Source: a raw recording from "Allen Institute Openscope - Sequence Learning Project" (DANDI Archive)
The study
Head-fixed mice on a running wheel passively watch three 2 s natural movie clips (A, B, C) while visual cortical areas are imaged before and after training on the fixed sequence A-B-C. It asks whether neurons come to predict a learned sequence, and whether this is common to several areas.

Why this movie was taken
It is one of many recordings, not chosen for its content. Awake male mouse 684475 (101 days, Cux2-CreERT2;Camk2a-tTA;Ai93) has no earlier training session on record; this is 54 min into the session. GCaMP6f in upper-layer excitatory neurons brightens when a cell fires. Two-photon imaging, posteromedial visual cortex (PM), 175 µm deep. Left: fluorescence. Right: dF/F against each pixel's median in this clip, 0 to +65%; flickering speckle is noise. 142 frames, 0-59.26 s, about 0.42 s apart, each averaging 4 raw frames, so brief events are blurred; 1.21 µm per pixel, smoothed, motion-corrected by the authors. Onsets (s), 2 s each: A 2.8, 14.8-22.8 (five in a row), 28.8, 32.8, 38.8-42.8 (three), 52.8; B 6.8, 46.8, 50.8, 54.8; C 0.8, 4.8, 8.8, 24.8, 26.8, 36.8, 44.8, 56.8; grey 10.8, 12.8, 30.8, 34.8, 48.8, 58.8. B is already on at 0 s. Running speed is 0 until 27 s, then 1-13 cm/s.

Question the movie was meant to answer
Which cells, if any, change in fluorescence, when, and is there any relation to the clips, grey screen or running?

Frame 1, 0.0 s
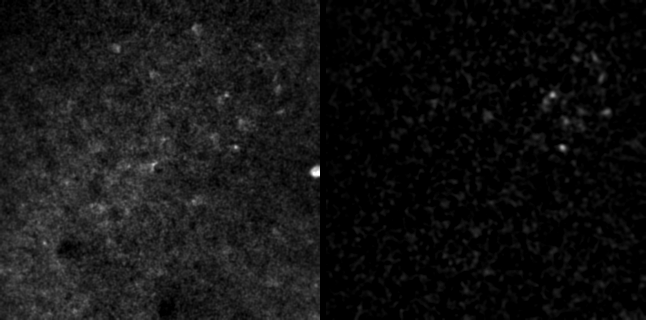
The system is a patch of upper-layer excitatory neurons in PM, a higher visual area that receives much of its input from primary visual cortex. When these neurons spike, calcium enters through voltage-gated channels and binds GCaMP6f, which brightens within tens to hundreds of milliseconds and fades over several hundred more, so each spot of raised dF/F reports recent firing. In other recordings, such cells respond sparsely to natural movies, often at particular moments in a clip, and running or arousal can change their gain. The mouse has no earlier training session on record, so the clips, grey periods and later running test sensory and behavioural drive, probably before any learned sequence prediction.

At this moment the mouse is still and about 1.2 s into clip B, and a small group of neurons is already active. Two compact spots stand well above their own medians, with about half a dozen weaker ones nearby, some elongated and possibly dendrites, while most of the field shows only noise. The very bright object at the field's edge shows no matching dF/F rise, so its brightness is not evidence of firing now. The dark gaps are probably blood vessels. One frame cannot tell whether clip B drives this group or whether it is firing spontaneously; the B repeats from 6.8 s will test that.

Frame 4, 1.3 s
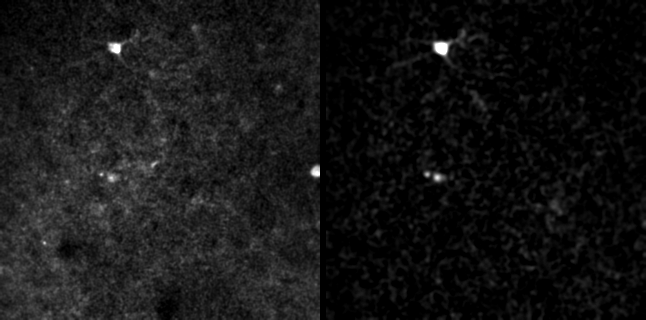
The active set turned over completely within about a second, as expected for sparse firing in upper-layer cortex. The group active at 0 s had fallen to near baseline by 0.4 s, while B was still on, so its firing was probably brief; GCaMP6f can clear a small calcium load that fast.

Around the switch to clip C at 0.8 s, two cell bodies and a pair of small neighbouring spots lit up. One neuron then climbed past the top of the dF/F scale, with calcium filling thin processes around its soma, which suggests a burst whose spikes back-propagated into the dendrites. The other soma was back near baseline by 1.3 s, so it probably fired only briefly. In the small pair, one spot dimmed as the other brightened, so they are probably not one compartment.

Running cannot explain this, since the mouse is still. The frame at 0.8 s straddles the switch too closely to separate a late-B response from C onset or spontaneous firing; C at 4.8 s will test the strong cell.

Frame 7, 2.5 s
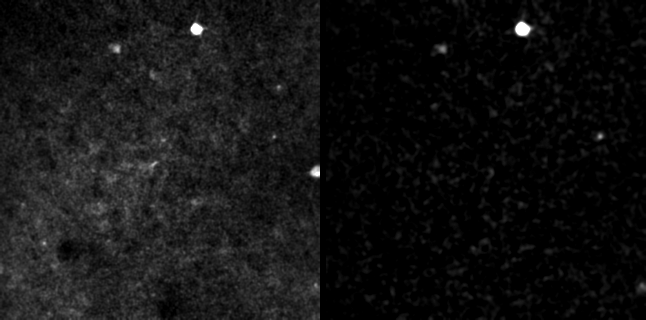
Activity passes from one neuron to another while clip C stays on. The strong cell stays at or near the top of the dF/F scale through 2.1 s, slightly smaller by then, and falls to about 23% at 2.5 s, so its firing has probably stopped or slowed sharply and calcium is being pumped out. Its thin processes fade before the soma, as expected where a large membrane area clears a small volume.

A second soma, quiet at 1.3 s, is clearly active at 1.7 s and off the scale at 2.1 and 2.5 s, suggesting sustained or repeated spiking, though saturation hides its peak. Its rise begins about 0.5-0.9 s into C, too late for a simple onset response but compatible with tuning to a later moment in the clip. A weak angular soma and a small neighbour also rise around 1.7 s. The overlap does not show that one cell drives another.

The small pair is nearly gone by 1.7 s, and a weak compact spot elsewhere appears at 2.5 s. The mouse is still, so running is not the cause. If C drives this order, it should recur after 4.8 s; otherwise spontaneous firing becomes likelier.

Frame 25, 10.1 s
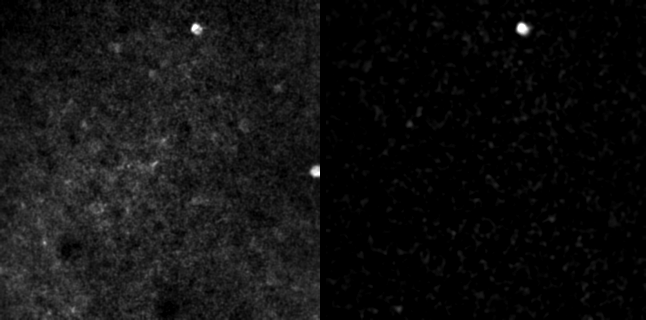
Two PM responses now recur with their clips. The small group that was active 1.2 s into the first B is raised again at 8.0 s, 1.2 s into the next B; most of its spots reappear at the same places, two linger weakly at 8.4 s, and all are gone by 8.8 s. Matching membership and timing make chance co-firing unlikely, so a moment in B probably drives it.

The second soma has been active in the later part of all three C showings. It is near baseline at 5.0 s, rises from 1.1 s into C to the top of the scale at 6.7 s, and rises again 0.9 s into the C that starts at 8.8 s. This repeated delay suggests that it responds to a later feature of C. Its high signal at 3.8 s, in A, probably reflects slow clearance or continued firing, but a smaller rebound at 8.0 s, in B, means that it also fires outside C. An angular soma is weakly raised about 1 s into the first two C showings, less in the third.

The strong cell fades and does not return in these C showings, so its first burst was not a reliable C response. The brief cell from 0.8 s fires again at 3.8 s, in A. The mouse is still, so running explains none of this.

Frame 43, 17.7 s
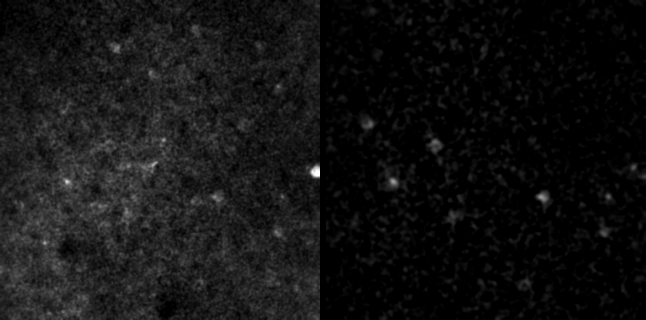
An early response to clip A now repeats in PM. One soma is bright at 15.1 s, 0.3 s into A, at baseline by 15.6 s, and active again at 17.2 s, 0.4 s into the next A; it was also weakly raised at 2.9 s, as the first A began. It probably prefers the opening of A. Several other somata and spots rise with it at 17.2 s, and at 17.7 s, 0.9 s into A, a partly different set of about six is moderately active, one a ring because GCaMP is largely excluded from the nucleus. Different cells may therefore prefer successive moments of A.

PM also fires sparsely without a movie. At 10.9 s, just as C gives way to grey, several winding processes near the centre of the field light up for one frame, either a last response to C or an offset response. The late-C soma is nearly clear by 11.8 s, then rises to about 20% at 12.2 and 12.6 s, still in grey; slow clearance cannot produce a rebound, so C biases this cell but is not required.

Late in that grey, a small spot and its attached thin process light up together, probably one active neurite. A spot smaller than a soma is off the scale at 13.9 s, and another at 14.7 s. The mouse is still.

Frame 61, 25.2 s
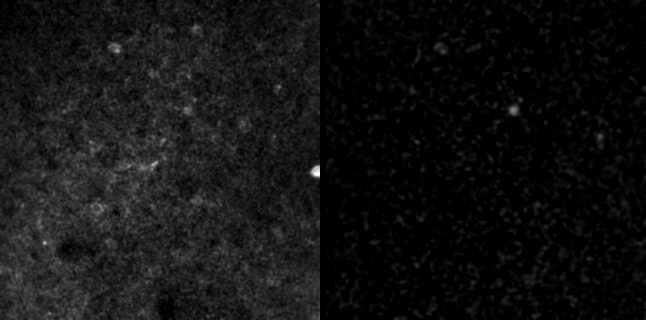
PM runs through a similar succession of cells as clip A repeats. The early-A soma is raised within 0.5 s of every onset, weakly at 18.9 s and more strongly at 21.0 and 23.1 s, usually with a small spot near the centre of the field. It has now fired near the start of all six A showings, the most regular stimulus link so far.

A soma beside a dark, probable vessel prefers a later moment. It is raised at 18.1-18.5 s (1.3-1.7 s into the second A), strongest at 20.2 s (1.4 s into the third) and raised again at 24.0 s (1.2 s into the fifth). A central soma joins it each time, weakly at 24.0 s, and a soma with a small satellite joins at 20.2 and 24.0 s. Both leading cells are at baseline by 22.7 s, which rules out leftover calcium. The timing is not exact: in the fourth A both are raised only at 21.4 s, 0.6 s in. The 17.7 s group is gone by 18.9 s and does not clearly reassemble at similar phases.

At 25.2 s, 0.4 s into C, the satellite-bearing soma stands out; it had dimmed at 24.8 s, so it probably fired again. The mouse remains still.

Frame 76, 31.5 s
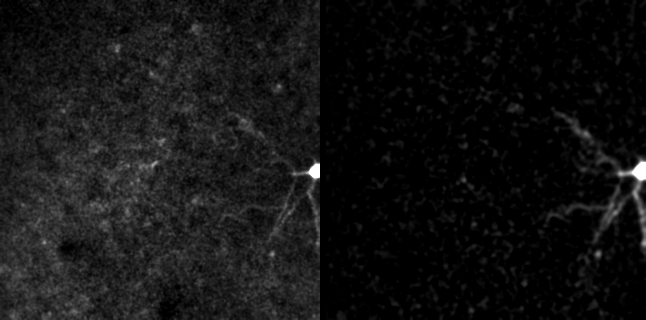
PM's late-C soma answers C for a fourth and fifth time, and the bright edge object turns out to be a neuron. The late-C soma, silent through five A showings, is faintly raised at 25.6 s, 0.8 s into C, and off the scale by 26.5 s, before running starts. It stays there through the second C to 29.0 s and is at baseline by 30.3 s. Clip C, not running, is therefore its likely trigger.

In the next A, now during running, the early-A soma is strong at 29.0 and 29.4 s, and several other somata brighten at 29.4 s, 0.6 s in. At 30.3 s, 1.5 s into A, a corner soma goes off the scale; at rest it was at most weakly raised late in A, so running may have raised its gain. The vessel-side cell is barely raised.

The edge neuron then takes on a very large calcium load. It shows no dF/F rise at 31.1 s, but by 31.5 s its soma is off the scale and several branching dendrites have lit up with it, most likely from a strong burst back-propagating into them; sampling is too coarse to show direction of spread. Its high resting fluorescence may reflect heavy GCaMP expression. Grey began 0.7 s earlier and running about 4.5 s earlier, so one event cannot be tied to either.

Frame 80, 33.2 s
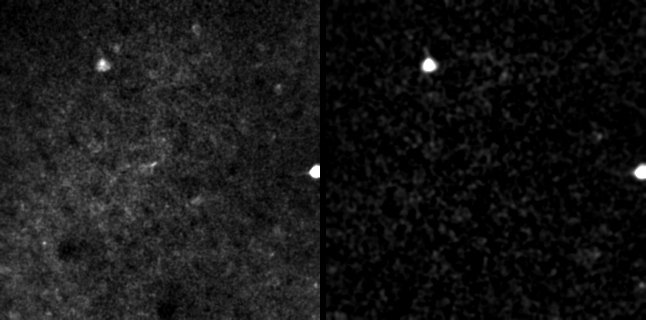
The edge neuron's burst is probably over: its dendrites lose nearly all their signal by 31.9 s, leaving only short stubs at the soma. The soma stays off scale to 33.2 s, its bright outline slightly smaller, which fits slow clearance of a large calcium load, though saturation could hide further spikes.

As those dendrites fade, a separate neurite becomes active. A compact spot, faint at 31.5 s, is off scale at 31.9 and 32.4 s along with an attached thin process; the process dims by 32.8 s and both are gone by 33.2 s. This opposite time course suggests another cell, possibly a dendritic trunk crossing the imaging plane where it gives off a branch. It is the same neurite that was active at 12.2-12.6 s, so it has now fired in grey twice, once at rest and once during running. PM stays active without a movie.

The early-A soma, quiet at 32.8 s as A began, is off scale at 33.2 s. It has now fired within about 0.5 s of the onset of every A showing, six at rest and two during running, so a fast response to the start of A is much likelier than spontaneous firing.

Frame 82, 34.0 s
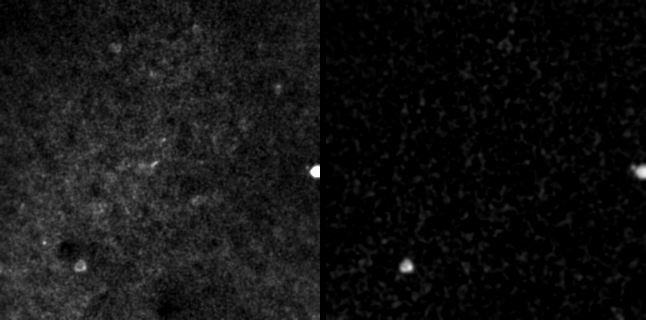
Clip A again recruits PM cells in sequence, from early to late in the clip. The early-A soma, off scale at 33.2 s, is faint by 33.6 s and at baseline by 34.0 s, so its spiking was probably a short burst near A onset. At 33.6 s, 0.8 s into A, about five other spots, some of them somata, are weakly raised; most are gone 0.4 s later. Similar group events came 0.6-0.9 s into A at 17.7 and 29.4 s, and some of the same somata recur across all three, which suggests a shared drive from that part of the clip.

The ring-shaped soma beside the dark, probable vessel, quiet at 33.2 s, rises at 33.6 s and brightens by 34.0 s, 1.2 s into A. It is the vessel-side cell that was active at similar phases at 18.1, 20.2 and 24.0 s. Its return strengthens that cell's link to A, now during running, but not the whole earlier four-cell group's.

The edge neuron finally drops below the top of the scale, supporting slow calcium clearance.

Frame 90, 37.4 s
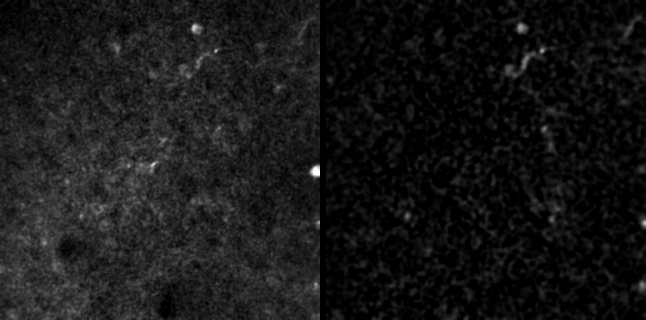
PM completes A with two late cells and falls nearly silent in grey before C recruits others. The vessel-side soma stays bright at 34.5 s, late in A, but is at baseline by 35.3 s, 0.5 s into grey, which fits a response confined to that clip. The corner soma is off scale at 34.5 s, 1.7 s into A, its second late-A response during running; it is gone by 36.1 s and weakly raised again at 37.0 s, as C begins. The edge neuron fades steadily from 34.0 s and is nearly gone by 37.4 s, supporting slow clearance without another large burst.

The late-C soma brightens modestly at 34.9 s, just into grey, so it again fires without C, and another soma follows at 35.3 s. By 36.1 s the field is quiet although the mouse is running.

At 37.4 s, 0.6 s into C, the late-C soma rises again. A winding neurite, faint at 37.0 s, brightens along its length, together with another process and scattered spots. The neurite was not evident at a similar phase of C at 27.3 s, so the clip alone does not explain it; a small axial brain shift during running could also bring neurites into focus.

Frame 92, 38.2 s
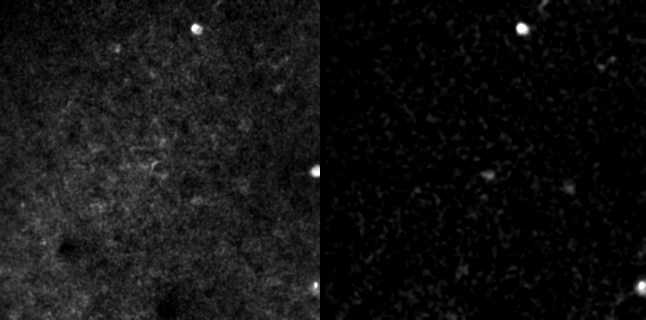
PM's late-C soma fires for a sixth C in a row while weaker C responses come and go around it. It climbs from 37.4 s through 37.8 s and is off scale at 38.2 s, 1.4 s into C, which suggests repeated spiking rather than one brief burst. It has now done this in every C showing, three of them entirely at rest, so the clip rather than running sets its timing.

An angular soma and a smaller neighbouring spot appear at 37.8 s, 1.0 s into C, and only the soma remains, faintly, at 38.2 s. The same pair was weakly raised about 0.9 s into C at 1.7 and 27.7 s, so it is probably a second, earlier C response of variable strength.

An edge-lying cell, faint at 37.8 s, goes off scale by 38.2 s, probably a sudden burst; it also brightened 1.4 s into C at 28.2 s. These different time courses suggest that each cell prefers its own moment of C.

The winding neurite is gone by 37.8 s. It stays dark as the late-C soma reaches its peak, so it is probably not that cell's dendrite; rapid clearance or a brief axial shift could explain its loss.

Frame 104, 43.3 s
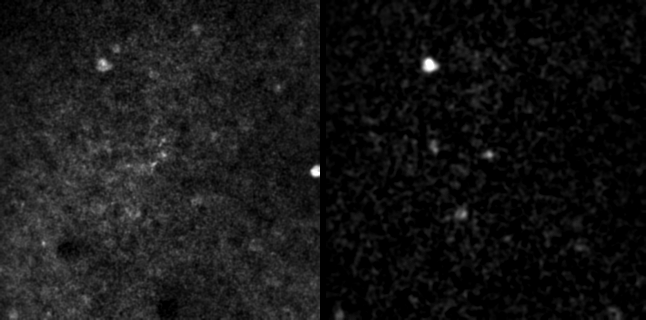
Repeating clip A three times shows PM neurons firing at their own phases of the clip. The early-A soma is active at 39.1 s (0.3 s into A), off scale at 41.2 s (0.4 s), faint by 41.6 s, and off scale again at 43.3 s (0.5 s), returning to baseline between showings. It has now responded in every A showing at rest and during running, with variable strength. A small central spot repeats with it at 39.1, 41.2 and 43.3 s.

About six somata brighten together at 41.6 s, 0.8 s into A, including the ring-shaped vessel-side cell. Several were also active 0.8-0.9 s into A at 17.7 and 33.6 s, so group membership repeats. One of them was already strong at 39.5-39.9 s in the showing before, while the vessel-side cell was not evident there, so individual responses are unreliable.

The corner soma is off scale at 40.3 s, 1.5 s into A, still strong at 40.8 s, faint at 41.6 s and off scale at 42.4 s, continuing its late-A preference during running. Ongoing running alone does not explain these phases. Of the two strong C cells, the edge-lying one is quiet by 39.1 s and the other by 39.9 s.

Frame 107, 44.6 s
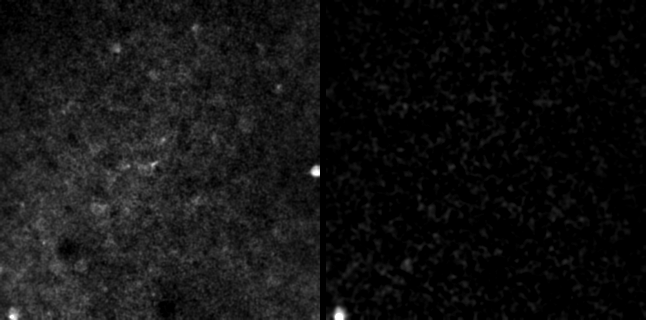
PM activity passes from early-A to late-A cells within one showing of the clip, as in earlier showings, which strengthens the idea that different neurons prefer different phases. The early-A soma falls from off scale at 43.3 s to a faint ring at 43.7 s and baseline by 44.1 s, so it probably fired a short burst and then stopped. At 43.7 s, 0.9 s into A, several other cells are weakly raised, among them somata from the 41.6 s group; most are gone 0.4 s later.

The ring-shaped soma beside the vessel brightens modestly at 44.1 s, 1.3 s into A, close to its earlier timing, but this response is weak.

The corner soma is faint at 44.1 s, then off scale at 44.6 s, 1.8 s into A and before C begins. It has now been strongly active late in all five A showings since running began, but only once, and weakly, late in the six A showings at rest. Running or arousal may therefore be boosting its response, though time and repetition changed as well. The early-A soma, by contrast, has fired in all eleven showings.

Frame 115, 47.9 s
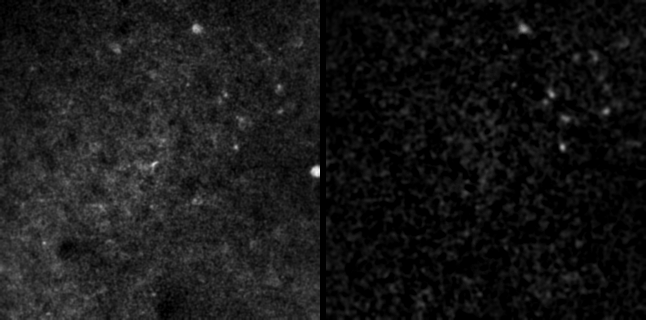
PM hands over from late-A firing to its late-C soma and then to the B group. The corner soma falls from off scale to faint by 45.0 s, 0.2 s into C, supporting its late-A preference, although brain motion could exaggerate so fast a loss at the field's edge.

The late-C soma, a faint ring at 45.0 s, is bright by 45.8 s and off scale from 46.2 s, suggesting sustained spiking through C, its seventh C response in seven showings. It fades by 47.9 s, during B, as firing slows and calcium clears. The angular soma appears at 45.8 s, 1.0 s into C, and is nearly gone 0.4 s later, repeating its timing at 37.8 s. The winding neurite stays dark at 45.4 s, 0.6 s into C, so it is not a reliable C response.

At 47.9 s, 1.1 s into B, about half a dozen small spots brighten together, probably dendrites or small parts of cells. They lie at the same places as the groups seen 1.2 s into B at 0.0 and 8.0 s, when the mouse was still. A moment in B therefore drives the same compartments at rest and during running.

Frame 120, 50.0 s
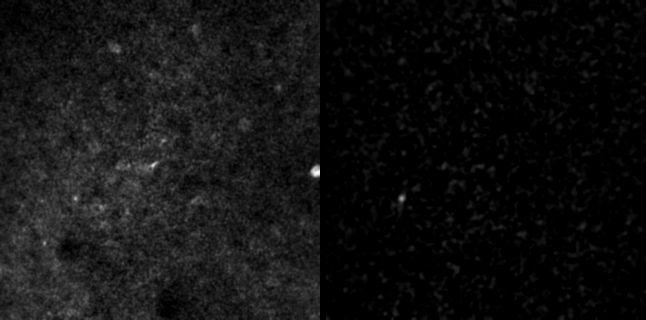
PM stays active to the end of clip B, then falls nearly silent in grey. The small spots seen at 47.9 s are slightly stronger at 48.3 s, weaken together by 48.8 s and are gone at 49.2 s. Their shared time course suggests branches of one or a few dendritic trees, though a common drive to separate cells would look similar.

Different somata follow at 48.3 s, 1.5 s into B: one is bright and the late-A corner cell is off scale. Both are almost gone 0.4 s later, so their firing was probably brief. The corner cell is therefore not exclusive to A. A third soma, beside the small spots, is weak at 48.3 s and peaks off scale at 48.8 s alongside a compact spot as B ends; both fade by 49.2 s.

An edge soma fires 0.4 s into grey and is faint by 49.6 s, either as an offset response or spontaneously. By 50.0 s only a small spot with a short process, probably a neurite, is active. The mouse has been running throughout, so running alone does not sustain firing.

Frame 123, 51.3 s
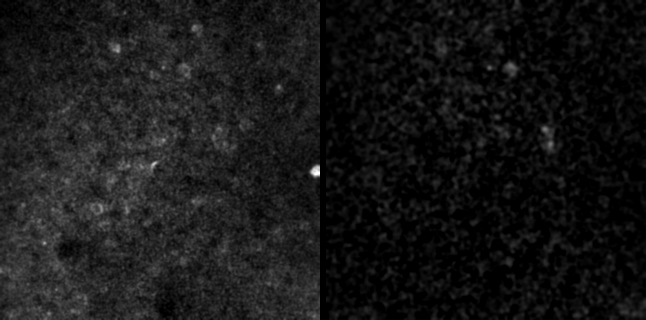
PM stays almost silent through the rest of the grey screen, then responds weakly soon after clip B begins. The small neurite active at 50.0 s is at baseline by 50.4 s, and no cell stands out then or at 50.9 s, about 0.1 s into B. This quiet stretch, with the mouse still running, again shows that locomotion alone does not keep these cells firing.

By 51.3 s, 0.5 s into B, one soma and a small spot beside it are modestly raised, as is a patchy ring-like structure that may be one cell or two abutting ones. Part of that structure was also faintly raised at 47.5 s, 0.7 s into the previous B, so it may prefer early B. None reaches the top of the scale, so each probably fired only a few spikes. The tissue between cells also brightens faintly across much of the field, as it did during the previous B. Active axons and dendrites driven by the clip could produce this, but a small focus shift during running could too.

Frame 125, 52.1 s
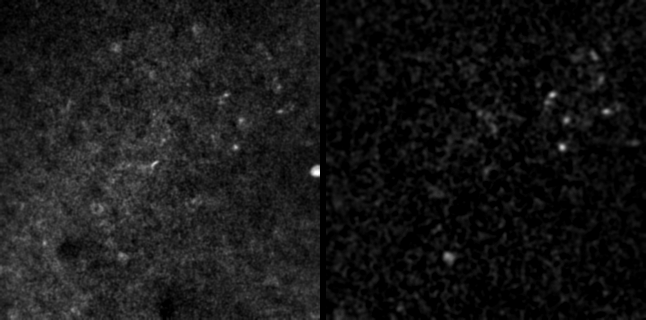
About 1.3 s into clip B, PM's small compartments fire together again, as at 47.9 s. At 51.7 s only one compact spot stands out, left from the patchy structure, while the other soma has almost returned to baseline, fitting a small calcium load. By 52.1 s that spot is gone and about half a dozen others, some elongated, are raised together in the same part of the field. A soma far from them is active too; it is the one that was bright 1.5 s into the previous B, so it may be a second B response.

The spots are smaller than somata and clustered, so they are probably branches of one or a few dendritic trees crossing the imaging plane. They are the same spots as at 0.0, 8.0 and 47.9 s, each 1.1-1.2 s into B, and they have stayed dark in A, C and grey. This makes the group one of the clearest clip links. The two earliest events came while the mouse sat still, so a focus shift during running cannot explain the group, though it could alter its brightness.

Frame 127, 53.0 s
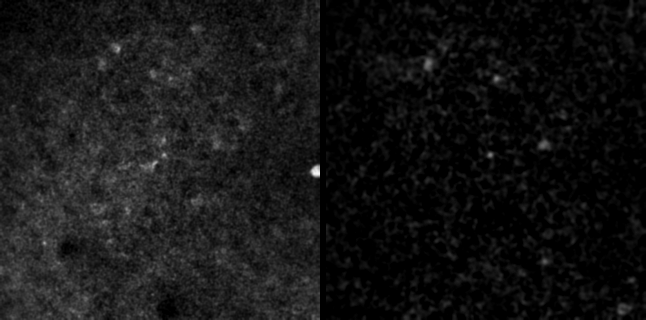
PM's small-compartment event winds down late in clip B as somata take over. The clustered spots all weaken by 52.5 s, 1.7 s into B, and are nearly gone by 53.0 s. Their shared decline fits branches of one or a few dendritic trees clearing calcium quickly, though separate cells driven together could look the same.

A soma among them, at baseline when the spots were brightest, rises only at 52.5 s and is still moderately raised at 53.0 s. It is the soma that peaked off scale at the end of the previous B, and a compact spot elsewhere again follows the same course. Their repeated lag argues against this soma's own back-propagating spikes having lit the branches; it is probably a different cell preferring a later moment of B. The distant soma active at 52.1 s holds to 52.5 s, then clears.

At 53.0 s, about 0.2 s into A, the early-A soma and the small central spot are raised. Both have repeatedly fired just after A onset and are quiet in late B, so this is probably the start of their A response.

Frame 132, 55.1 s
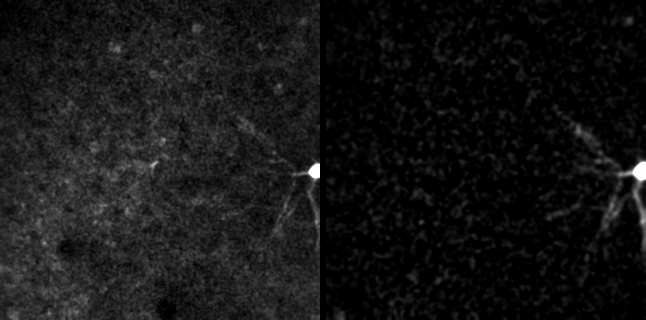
The edge neuron fires a second large burst, this time around the switch from clip A to B. Its soma shows only a faint rim at 54.6 s, which could be its first spikes or a slight shift. By 55.1 s, 0.3 s into B, it is off scale and its branching dendrites have filled, again fitting back-propagating spikes. Both of its bursts appeared within 0.7 s of an A ending, during running, but ten other A endings drew no burst, so neither factor is sufficient.

Before that, cells again take turns through A. The early-A soma and the small central spot raised at 53.0 s strengthen at 53.4 s, 0.6 s into A, alongside other weak somata, then fade; this is the soma's twelfth A response in twelve showings. A soma from the earlier mid-A groups jumps off scale at 53.8 s, 1.0 s into A, and clears by 54.6 s; an edge-side soma peaks at 54.2 s. The late-A corner soma rises at 54.2 s, is off scale at 54.6 s and is nearly gone by 55.1 s, so it has fired late in all six A showings during running.

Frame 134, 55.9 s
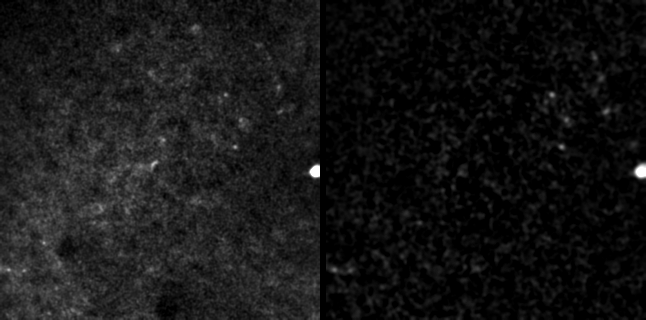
PM lights up the same small compartments again about 1.1 s into clip B. At 55.5 s, 0.7 s into B, only one elongated spot stands out besides the edge neuron; it was also raised 0.5-0.7 s into the two previous B showings, so it probably prefers early B. By 55.9 s it is nearly gone, and about half a dozen weak spots are raised together, mostly clustered, with a short process at the opposite edge of the field. The clustered spots match those seen in each of the four earlier B showings, two with the mouse still. A shared drive from that part of B is therefore well supported, and a focus shift during running is not needed to explain it.

As after its first burst, the edge neuron's dendrites lose their signal within 0.4 s while its soma stays off scale. Thin dendrites probably clear calcium faster than the heavily loaded soma, though further somatic spikes cannot be excluded.

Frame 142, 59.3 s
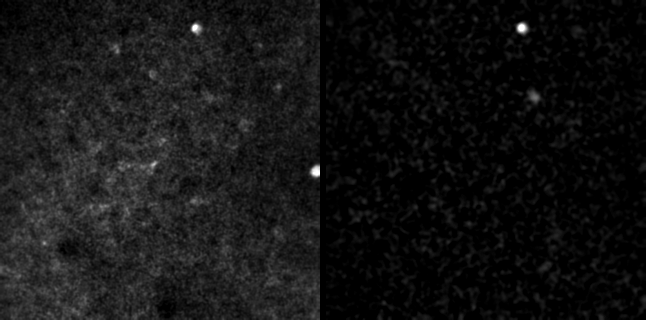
PM finishes the recording with another handover, from the B group to the late-C soma. The clustered spots strengthen together at 56.3 s, 1.5 s into B, while the late-B soma beside them turns on and the distant B soma goes off scale. By 57.2 s only the neighbouring late-B soma remains of these, faintly. Different cells then appear briefly in the first second of C, several of them at phases where they fired in earlier C showings. The late-C soma, slightly raised at 58.0 s, is off scale at 58.8 s with a faint thin process beneath it, possibly its dendrite filling. At 59.3 s, in grey, it is still bright but the process has faded, which fits slow clearance from the soma. It has now fired in all eight C showings. A weaker soma also appears in grey; it was active at the same point, 0.5 s into grey, at 35.3 s.

The edge neuron drops below the top of the scale by 56.3 s and is at baseline by 58.8 s. Its soma clears faster than after the first burst, probably after a smaller calcium load.

Overall, the late-C soma, the early-A soma and the B compartments each responded in every showing of their clip. Running alone does not sustain activity, and nothing here demonstrates sequence prediction.

